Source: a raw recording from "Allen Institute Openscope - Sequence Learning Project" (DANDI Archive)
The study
Head-fixed mice on a running wheel passively watch three 2 s natural movie clips (A, B, C) while several visual cortical areas are imaged, before, during and after training on a fixed A-B-C sequence. It asks whether cortical neurons come to predict a learned sequence, and whether this is common to several areas.

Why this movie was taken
One of many recordings, not selected for its content; random order, no earlier A-B-C training on record. Awake male mouse 683238 (99 days; Cux2-CreERT2;Camk2a-tTA;Ai93), 38 min into the session. Two-photon imaging of posteromedial visual cortex (PM), 167 µm deep; GCaMP6f in upper-layer excitatory neurons brightens when a cell fires. Left: fluorescence. Right: dF/F against each pixel's clip median, 0% black to +34% white, extra smoothing. Flickering speckle is noise. 142 frames, 0 to 59.32 s, about 0.42 s apart, each averaging 4 raw frames, so brief events are blunted. Pixels 1.21 µm. Onsets (s): A 2.8, 18.8, 20.8, 36.8, 44.8, 54.8; B 0.8, 6.8, 8.8, 10.8, 14.8, 22.8, 28.8, 30.8, 32.8, 34.8, 50.8, 58.9; C -1.2, 16.8, 40.8, 42.8, 46.8; grey 4.8, 12.8, 24.8, 26.8, 38.8, 48.8, 52.8, 56.8. Recorded running speed is about 0 throughout. Motion-corrected by the authors; view may be rotated or mirrored.

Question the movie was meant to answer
Where and when does fluorescence change in this field, and does any change relate to the clips or grey screen?

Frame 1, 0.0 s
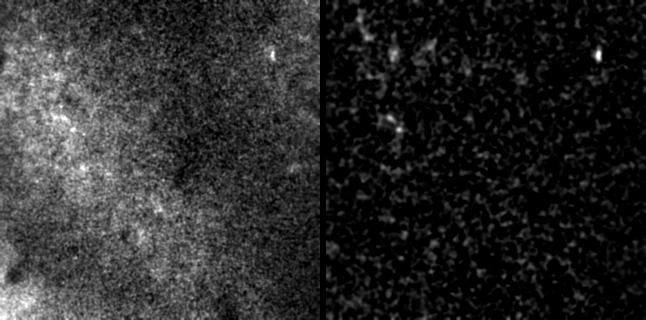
These are upper-layer excitatory neurons of PM, a higher visual area, seen in a thin optical section through their cell bodies and the surrounding mesh of dendrites and axons. When such a neuron fires, calcium enters through voltage-gated channels and binds GCaMP6f. The signal rises within tens to hundreds of milliseconds and decays over roughly a second, so it reports recent bursts better than single spikes. Layer 2/3 neurons elsewhere in visual cortex fire sparsely, each to particular features, and PM also receives input from primary visual cortex and feedback. The study asks whether experience adds prediction of the next clip. Here the order is random and no A-B-C training is on record, so any activity tests stimulus drive or spontaneous firing, with little running to raise arousal.

At this moment, 1.2 s into a C clip, most of the tissue is near its own baseline. A compact, elongated source near one edge is well above its median, probably a small soma or a piece of a process, and a paired, streak-like source in the brighter neuropil band looks more like dendrite. A few weaker patches lie nearby. Dark gaps in the neuropil are probably vessels or unlabelled cells. One frame cannot tie this activity to C.

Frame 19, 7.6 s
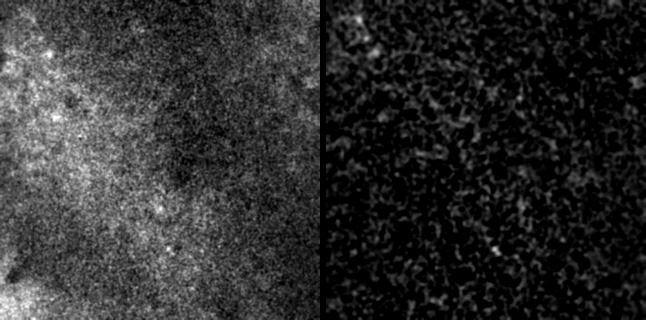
Individual PM neurons fire in turn rather than as a population, as expected for sparse layer 2/3 coding. The first elongated source has faded by 0.8 s, when a rounder, soma-like source not far away is already bright, just as B begins. That leaves B little time to drive it, so late C content or spontaneous firing is likelier; its calcium stays up to 2.1 s and has gone by about 2.9 s. A compact source in the neuropil band flashes at 4.2 s, late in A. A strong source cut by the field edge is absent at 3.8 s, rises at 4.6 s as A gives way to grey, stays bright through 6.3 s and is gone by 7.6 s. Its persistence suggests a sustained or repeated burst, but its onset could fall late in A or at the switch to grey. Another compact cell lights up at 6.3 s, still during grey, so firing does not require a clip.

Now, 0.8 s into the next B, the soma-like cell of 0.8 to 2.1 s is quiet, which argues against a reliable early-B response. A beaded streak near the corner is active again where weak patches lay during C, probably the same process. The neuropil looks slightly raised, perhaps from shared input, but this is close to noise.

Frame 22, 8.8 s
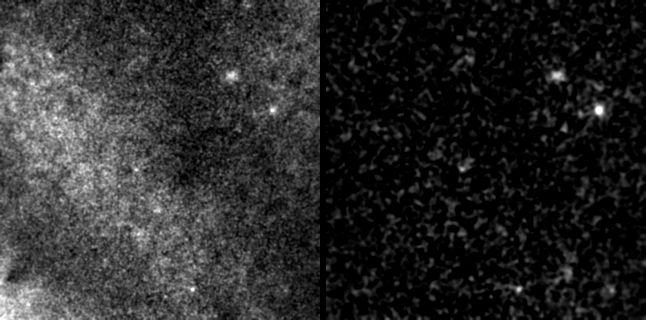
The soma-like PM neuron that fired earlier now fires again, this time late in a B clip. It switches on at 8.4 s, 1.6 s into B, and stays up at 8.8 s, consistent with a short burst and slow GCaMP6f decay. In the previous B it was bright from clip onset and silent this late, so the two bursts do not yet share a B phase. Nearby, a smaller, stronger source appears at 8.8 s, at the very end of B; it was also briefly raised at 2.9 s, just after the previous B ended. Its size suggests a dendrite cut in cross-section, though a soma grazed by the optical plane is possible. A weak soma-sized source elsewhere rises at 8.0 s, 1.2 s into B, and is gone by 8.4 s, so it was probably a few spikes at most.

The next B starts at about 8.8 s, leaving little time for visual delay and indicator rise, so late content of the first B or spontaneous firing is likelier. If B drives the soma-like cell, it should fire again near 10.4 s. The corner streak is quiet by 8.0 s, and the slight neuropil rise was not sustained, so noise explains it better than shared input.

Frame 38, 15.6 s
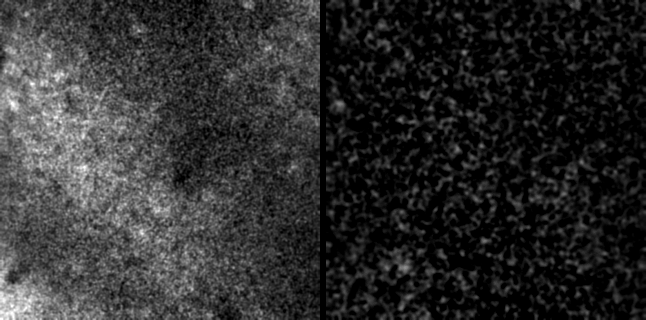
The soma-like PM neuron fires late in a B clip again, and another neuron appears tied to grey. The soma-like cell keeps a faint residue to 10.1 s and is quiet at 10.9 s, so the burst predicted for 10.4 s probably failed; early in that B the elongated source of the first C fires instead, at 9.3 and 9.7 s. In the next B, at 12.2 s, the soma-like cell is far brighter, 1.4 s in, and it stays up at 12.6 s, when a compact soma in the neuropil band also flashes. Late bursts in two of the last three Bs fit unreliable tuning to late B content, but spontaneous firing remains possible.

The strong edge-cut source, at the same place as in the previous grey, is absent at 12.6 s, rises by 13.0 s, just after the switch to grey, stays strong to 14.7 s, and is nearly gone 0.8 s into B. Repetition favours sustained grey drive or an offset response over a late-A response; the 24.8 s grey will test this. A ring-shaped neuron, its nucleus excluding GCaMP6f, also flashes at 13.5 s.

By 15.6 s only weak signals near noise remain.

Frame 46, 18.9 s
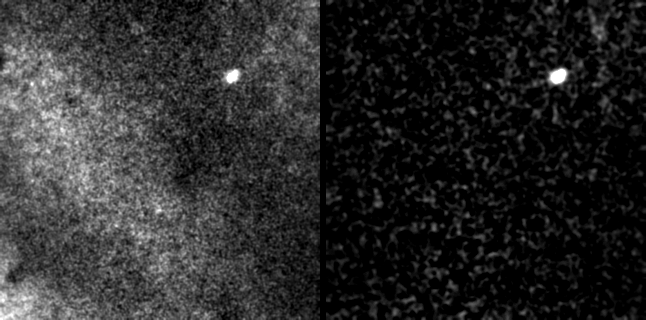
The soma-like PM neuron fires late in B for a third time and then keeps firing through C. Quiet at 16.0 s, it exceeds the display limit by 16.4 s, 1.6 s into B, much as at 8.4 and 12.2 s. Three of the last four Bs have now recruited it late, so late B content is its likeliest drive. It partly decays by 16.8 s, is strong again at 17.7 s, dims at 18.1 s and peaks at 18.9 s. Those later rises imply renewed spiking, since slow GCaMP6f decay alone could only fall.

Firing in C shows that the cell is not exclusive to B. The 18.9 s peak comes as C gives way to A, too soon to credit A, and the cell was also bright as the first C ended, at 0.8 s. It may therefore prefer a second moment near the end of C. The smaller source nearby peaks at 16.8 s and fades after 17.2 s. It is the one seen at 8.8 s, again about 2 s into B, so the pair probably shares late-B drive or belongs to one neuron.

An elongated source flashes at 17.7 s, 0.9 s into C, and is nearly gone by 18.1 s. It lies across the field from the one active at 0.0 s, which stays quiet in this C, so the two do not support a C response.

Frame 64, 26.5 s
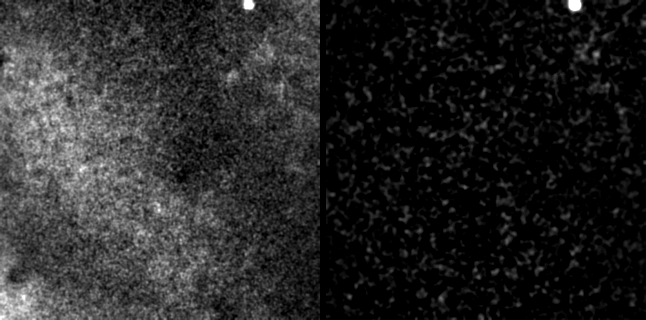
The edge-cut PM neuron fires in grey for a third time, and the late-B neuron has fired in yet another B. The edge-cut cell is silent 0.4 s into this grey and strongly active by 1.3 s. Two of these greys followed B and one followed A, so grey itself explains the firing better than late-A content. Its delay varies, however: it was already rising around the switch to the first grey, which argues against a fixed-latency offset response. Chance cannot be ruled out with three cases; the B at 28.8 s should silence it.

The late-B soma returns to baseline by 20.2 s and stays quiet through the second A. It rises at 24.0 s, 1.2 s into B, exceeds the display limit at 24.4 s and fades through 25.2 s. It has now burst late in four of the last five Bs, which strongly supports mid-to-late B drive, though its firing in C remains unexplained. A second soma-sized source with an adjoining streak, perhaps its dendrite, is active with it at 24.0 and 24.4 s.

A soma in the neuropil band is weakly active 0.6 s into the first A and 1.1 to 1.5 s into the second, a candidate A response. A smaller source, probably dendritic, appears at 25.2 s; all but the edge-cut cell are quiet by 26.5 s.

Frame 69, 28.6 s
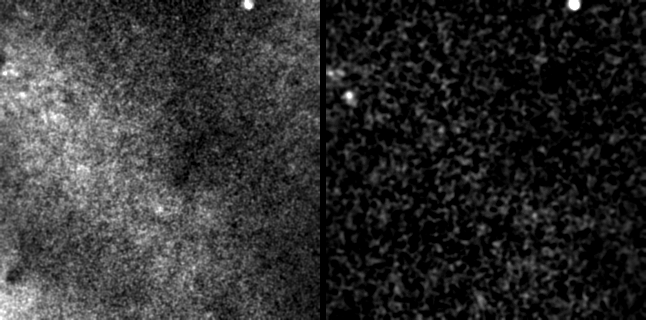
The edge-cut PM neuron fires in at least two bursts within one continuous stretch of grey. Its signal is saturated at 26.9 s, falls to a small remnant by 27.8 s, then is strong again at 28.2 and 28.6 s. Indicator decay cannot produce that recovery, so the cell has spiked again. No clip ended at 26.8 s, where one grey period ran into the next, so the second burst cannot be a simple clip-offset response. Grey more likely permits firing, perhaps by removing clip-driven suppression, while recurrent or spontaneous input sets the timing. B at 28.8 s still has to show whether a clip silences it.

Other neurons join without any visual change. A small source at the opposite edge flashes at 27.8 s and a pair lies near there at 28.6 s, possibly pieces of one process. Beside it, a compact source, perhaps a small soma or a dendrite, appears at 28.2 s and strengthens by 28.6 s. All this precedes B, so B did not cause it. A slight rise in neuropil remains close to noise.

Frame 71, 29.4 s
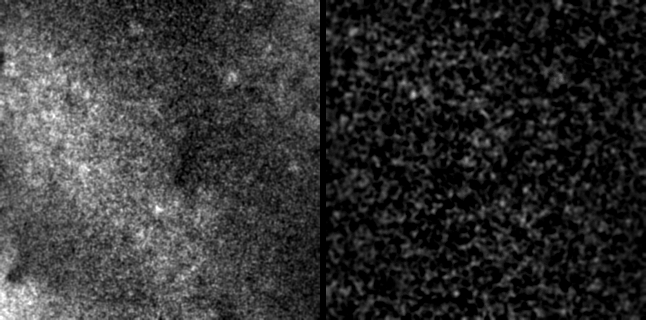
The edge-cut PM neuron goes quiet around the start of B, as predicted, but B may not be the cause. Its signal has already dropped sharply by 29.0 s, about 0.2 s into the clip, and is at baseline by 29.4 s. After visual delay and GCaMP6f decay, that leaves little time for clip-driven suppression, so the burst probably ended on its own. The small sources at the opposite edge fade together with it.

The late-B neuron begins to brighten as this happens. Its soma, dark at 28.6 and 29.0 s, is ring-like and visible at 29.4 s, 0.6 s into B, although it barely clears the noise in dF/F. Fine structure elsewhere is no sharper overall, so a few spikes explain this better than a change of focal depth. If this is the start of another late-B burst, it should strengthen within a second.

The whole field is about 2% brighter, perhaps from weak shared input to the neuropil. No other source stands out clearly 0.6 s into B.

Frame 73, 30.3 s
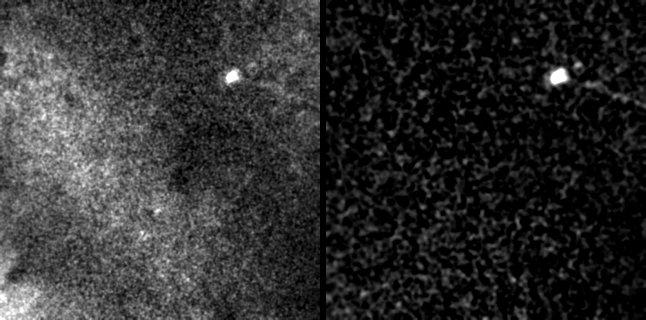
The late-B PM neuron fires a strong burst in the second half of this B clip while the rest of the field stays near baseline. Its ring-like soma, faintly raised at 29.4 s, is clearly active by 29.9 s, 1.1 s into B, and beyond the display limit by 30.3 s. The brightening is confined to one cell, so it reports calcium entry. The growth over three frames suggests continued spiking, although frame averaging could have caught only the start of the burst at 29.9 s.

A thin, beaded streak near the soma brightens by 30.3 s, probably its dendrite, carrying calcium from back-propagating spikes. A small adjacent spot may be another piece.

This is the same cell that burst 1.2 to 1.6 s into four earlier Bs. Five of the last six Bs have now recruited it at about this phase, so late-B tuning is well supported, despite the failed B near 10.4 s. The B starting at 30.8 s tests it again: renewed firing should come near 32 s.

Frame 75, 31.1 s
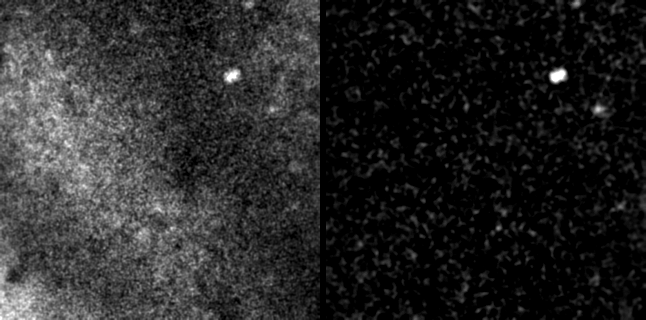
The ring-like PM neuron's burst is probably winding down, leaving calcium to clear slowly. Its soma stays beyond the dF/F display limit through 31.1 s, but looks smaller and somewhat dimmer in the raw fluorescence, consistent with GCaMP6f decay. The adjoining streak is already lost by 30.7 s. If it is this cell's dendrite, its high surface-to-volume ratio would clear calcium faster than the soma.

Several other sources are active together at 30.7 s, 1.9 s into B. Two have been seen at this phase before. The compact source with short extensions in the neuropil band, probably a small soma, also flashed 1.8 s into B at 12.6 s, and is gone by 31.1 s. The small source beside the ring-like neuron also lit about 2 s into B at 8.8 and 16.8 s, and it persists more weakly. Repeated co-activity favours shared late-B drive over chance. The elongated source above it joins briefly, but has no such record.

At 31.1 s, 0.3 s into the next B, the remaining signals are best read as carryover. The test near 32 s now requires a fresh rise.

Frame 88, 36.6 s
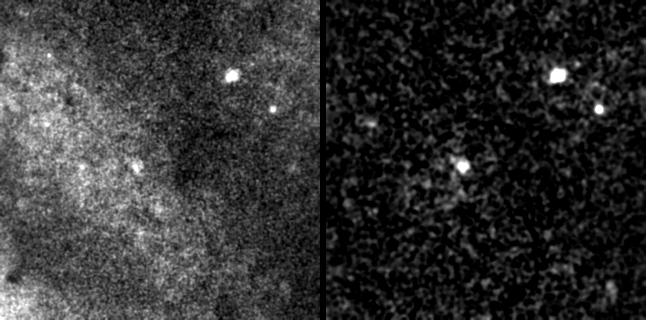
The ring-like PM neuron skips one B, then bursts late in each of the next two. It is at baseline at 32.0, 32.4 and 32.8 s, so the test near 32 s failed. In the third consecutive B it is weakly raised at 33.7 s and beyond the display limit at 34.1 s, 1.3 s in, but has mostly faded by 34.5 s, as after a brief burst. In the fourth it fires at 35.3 s, 0.5 s in and together with the elongated source, dims, then bursts again at 36.2 and 36.6 s, 1.4 to 1.8 s in. A starts only at 36.8 s, so it cannot be the cause.

Recovery during continuous B argues against simple adaptation to the clip. Both skipped Bs, this one and the one from 8.8 s, began while the previous burst was still clearing, so the cell's own after-effects may gate an otherwise consistent late-B drive.

The small source beside it, also active at 30.7 to 31.1 s, is bright again. This repeated pairing suggests shared input or a dendrite of the same neuron. The soma in the neuropil band seen at 12.6 and 30.7 s joins them, 1.8 s into B, so at least three sources share this clip phase.

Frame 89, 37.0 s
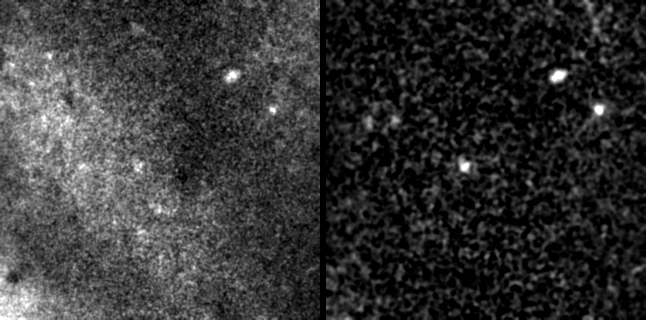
The ring-like PM neuron is probably past the peak of its late-B burst, and its calcium is clearing as A begins. Its soma still exceeds the dF/F display limit, but the bright area has shrunk and its raw fluorescence has dimmed, as GCaMP6f decay would produce. The soma-like source in the neuropil band shrinks as well. At 0.2 s into A, the clip has had little time to affect either cell.

The small source near the ring-like neuron barely weakens and looks slightly broader in dF/F. A thin dendrite of that neuron would be expected to clear at least as fast as the soma, so this favours a separate cell, perhaps a soma grazed by the optical plane, sharing input or still spiking. Display saturation makes that tentative.

Two faint patches rise in the neuropil band. One, about 15% above baseline and clear of noise, sits where a soma fired in the two earlier As, so that cell may be starting again, although 0.2 s is early for visual drive. No new strong source appears; any A response should grow over the next second.

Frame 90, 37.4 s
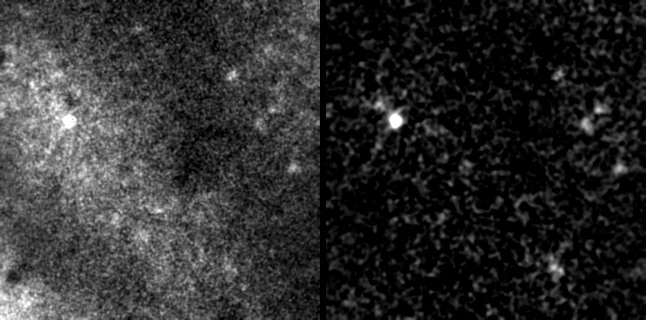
A PM neuron in the neuropil band fires strongly 0.6 s into A, its third response to this clip. Its compact soma exceeds the dF/F display limit, and thin streaks run from it in opposite directions, probably dendrites loaded with calcium by back-propagating spikes. The same soma was weakly active 0.6 s into the A of 18.8 s and 1.1 to 1.5 s into the A of 20.8 s, and was quiet in B and grey between. It sits on one of the patches at 37.0 s, so the burst had begun by about 0.2 s, little time for visual drive. An early-A feature with variable strength is the likeliest drive, though spontaneous firing remains possible. The A at 44.8 s tests this near 45.4 s.

The ring-like neuron and the soma-like source active with it have fallen to near baseline, consistent with their bursts ending. The small source beside the ring-like neuron has fallen by half, so its slower decay argues only weakly for a separate cell. Several weak sources appear elsewhere, possibly a few spikes each.

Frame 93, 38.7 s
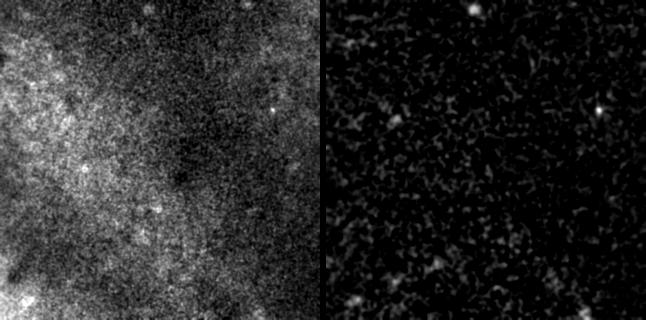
The neuropil-band PM neuron keeps its calcium high through most of A, then lets it fall before the clip ends. Its soma still exceeds the dF/F display limit at 38.3 s, 1.5 s into A, but is only weakly raised by 38.7 s. Because clipping hides the peak, either continued spiking or slow clearance from one large burst could explain the plateau. The fall precedes grey at 38.8 s, so grey did not end the activity. The thin streaks mostly fade earlier, as expected of dendrites clearing calcium faster than the soma.

Other elements follow their own timing. A patch in another part of the field is active at 37.4 and 37.9 s and is gone by 38.3 s, probably a short burst. The small source beside the ring-like neuron stays raised through 38.7 s, more than a second after that neuron fell silent, while a broader patch next to it fades. Such independent persistence favours a separate neuron or process over a dendrite of the ring-like cell. A compact, possibly somatic source near the field edge appears only at 38.7 s, too early to credit grey. Late A or spontaneous firing remains possible.

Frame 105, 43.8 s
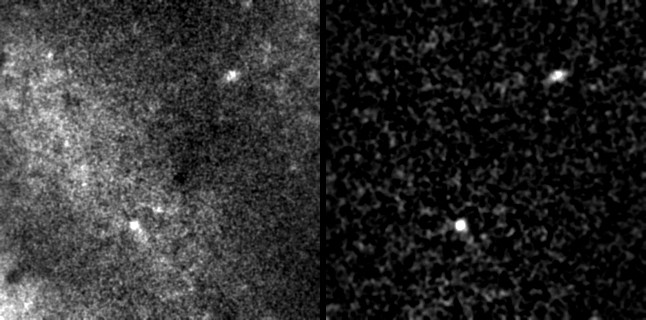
A compact PM source in the neuropil band gives the clearest mid-C candidate so far. It is at baseline 0.4 s into the first C, weakly raised at 0.9 s, beyond the dF/F display limit at 1.3 s, back near baseline 0.1 s into the next C, and beyond the limit again at 1.0 s. Two rises at similar clip phases suggest tuning to C content, although it was silent in the earlier Cs. The C at 46.8 s tests this near 48 s.

A soma-like source fires in grey from 39.5 to 40.4 s, then is quiet by 41.2 s. The edge-cut grey-active neuron also fires, from 39.5 s, 0.7 s into grey, with a second rise at 40.8 s that leaves a remnant 0.4 s into C. That is the fourth grey stretch in which it has fired.

The ring-like late-B neuron is already bright 0.1 s into the second C and rises again 1.0 s in. The first rise is too early for that clip, but it comes 2.1 s after the first C began, as at 18.9 s and probably 0.8 s. A second response near the end of C therefore looks likely. The elongated source active in the first C of the recording stays quiet, so it has no C link.

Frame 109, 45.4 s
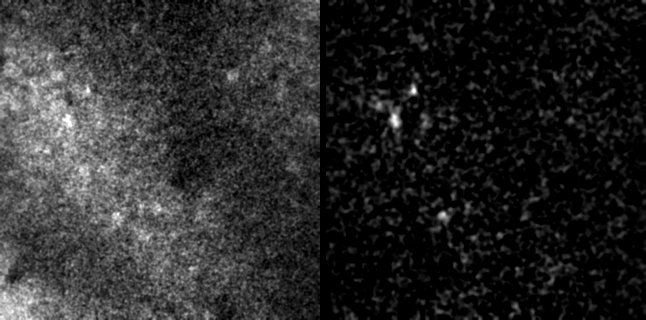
The candidate C-responsive PM neuron finishes its burst within the clip: its source stays beyond the dF/F limit 1.4 s into C, is only a remnant at 1.8 s and has gone 0.2 s into A. A did not end it, so brief mid-C drive followed by GCaMP6f clearance fits, though a spontaneous burst would look the same.

The ring-like neuron, across the dark zone, is bright at 43.8 s, near baseline at 44.2 s, bright again at 44.6 and 45.0 s, and back near baseline at 45.4 s. Fine structure elsewhere does not blur with it, so these are separate bursts. The second spans the end of C, as at 0.8, 18.9 and 42.9 s. All four Cs so far have ended with this cell firing, so it probably responds to a late feature of C as well as of B.

At 45.4 s, 0.6 s into A, the neuropil-band soma that fired at 37.4 s is active again, as its early-A test predicted. It is weaker and briefer, with short extensions rather than long streaks, and two other small sources join it. It has now fired in four As running, so early A content very probably drives it, with variable strength.

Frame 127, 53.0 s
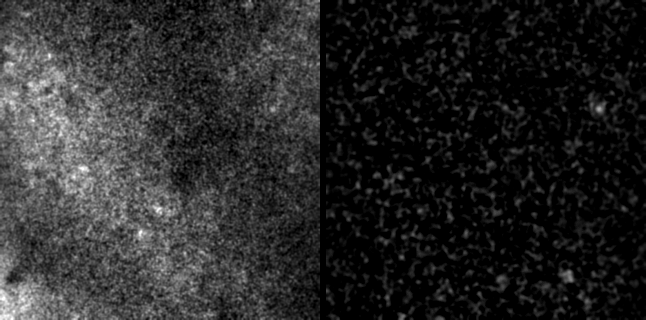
The edge-cut PM neuron again fires in grey. It is silent 1.3 s into grey, beyond the dF/F display limit by 1.7 s, and quiet 0.9 s into the following B. This grey followed C, so its firing does not depend on which clip came before. The grey at 52.8 s tests it again by about 54.5 s.

The two candidate C relations both fail in this C. The neuropil-band source is at baseline at 48.0 s, 1.2 s in, a phase at which it was saturated before, so reliable C tuning is unlikely. The ring-like neuron is only weakly raised at 47.5 s and silent as C ends. It then skips B too, staying within about 10% of baseline from 51.3 to 52.6 s. Two misses in a row suggest reduced excitability rather than a change of clip.

A corner source is active late in A, at 46.3 and 46.7 s, as it was late in the A before, at 38.7 s. The elongated source fires early in B, at 50.9 and 51.3 s, as at 9.3 and 35.3 s. At 53.0 s the small source beside the ring-like neuron is weakly raised just after B ends, its usual phase, and another weak soma-sized source joins it; only 0.2 s into grey, late B is the likelier cause.

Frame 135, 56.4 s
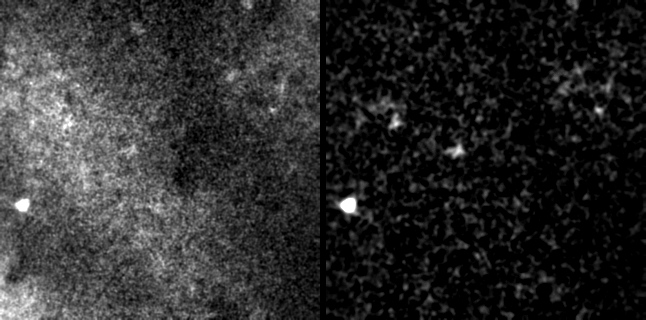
The edge-cut PM neuron passes its grey test. It is silent 1.5 s into grey, beyond the dF/F display limit at 1.9 s, just before A, and still bright 0.3 s into A. By 1.2 s into A it has gone, as its burst ends and GCaMP6f clears. This strengthens the link to grey, but its onset was earlier in some other greys, so grey probably permits firing rather than timing it. A separate compact source flashes with it at 54.7 s.

A then recruits different neurons. The neuropil-band soma of earlier As is weakly raised from 0.3 s, clear by 56.0 s, 1.2 s in, and persists at 56.4 s. It has now fired in the last five As, so A content is its likely drive. A soma near another edge is weakly raised 1.2 s into A and far beyond the limit at 1.6 s, so it probably fired a strong burst. It was also weakly active at the same phase of the A at 20.8 s, though not in the others, so late-A drive would be unreliable. A second neuropil-band source joins at 56.4 s. Grey starts only at 56.8 s and cannot be the cause.

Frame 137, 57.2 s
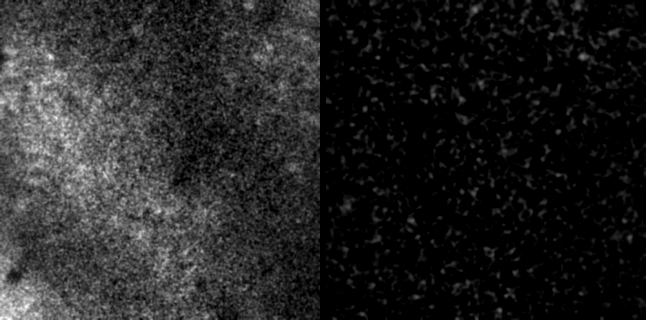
The edge soma's late-A burst ends and its calcium clears. The soma shrinks from far beyond the dF/F limit to a small bright core by 56.8 s, as A gives way to grey, and leaves only a faint residue at 57.2 s. Most of the fall comes before grey could act, so the cell probably stopped firing on its own and GCaMP6f decay followed.

The two neuropil-band sources are lost by 56.8 s, sooner than the soma. Weaker calcium loads would sink into noise first. The whole field is about 2% dimmer at 57.2 s, which may hide the faintest remnants but cannot account for these losses.

The edge-cut grey-active neuron is weakly raised at 56.8 s, too early to credit grey, and falls back by 57.2 s. A few spikes at the end of A would explain it, as in its early rise around the switch to the first grey. No strong source is active 0.4 s into grey. That does not count against this neuron, which was also silent this early in several greys; its test runs until B at 58.9 s.

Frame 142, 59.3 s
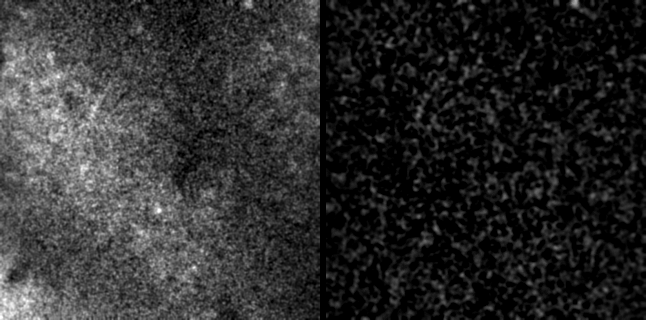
The edge-cut PM neuron fires in this last grey too. It is raised by 57.6 s, 0.8 s into grey, reaches the dF/F display limit at 58.1 s, dips at 58.5 s and is strong again at 58.9 s, though less so than in most earlier greys. The recovery suggests a second burst, but small tissue shifts easily change how much of a soma cut by the edge is sampled. By 59.3 s, 0.4 s into B, it is much weaker. As before, its bursts may simply have ended, and no later frame shows whether B keeps it quiet.

The rest of the field stays sparse. At 59.3 s the neuropil rises by about 1%, while a thin process and a point-like source stand out without strong dF/F, so early B recruits no clear cell. The ring-like neuron is also quiet, but its phase of B has not yet come.

Over the minute, three relations repeat: this neuron in grey, the ring-like neuron and its companions late in B, and a neuropil-band soma in A. Each response varies in strength or fails at times, and nothing here tests sequence prediction.

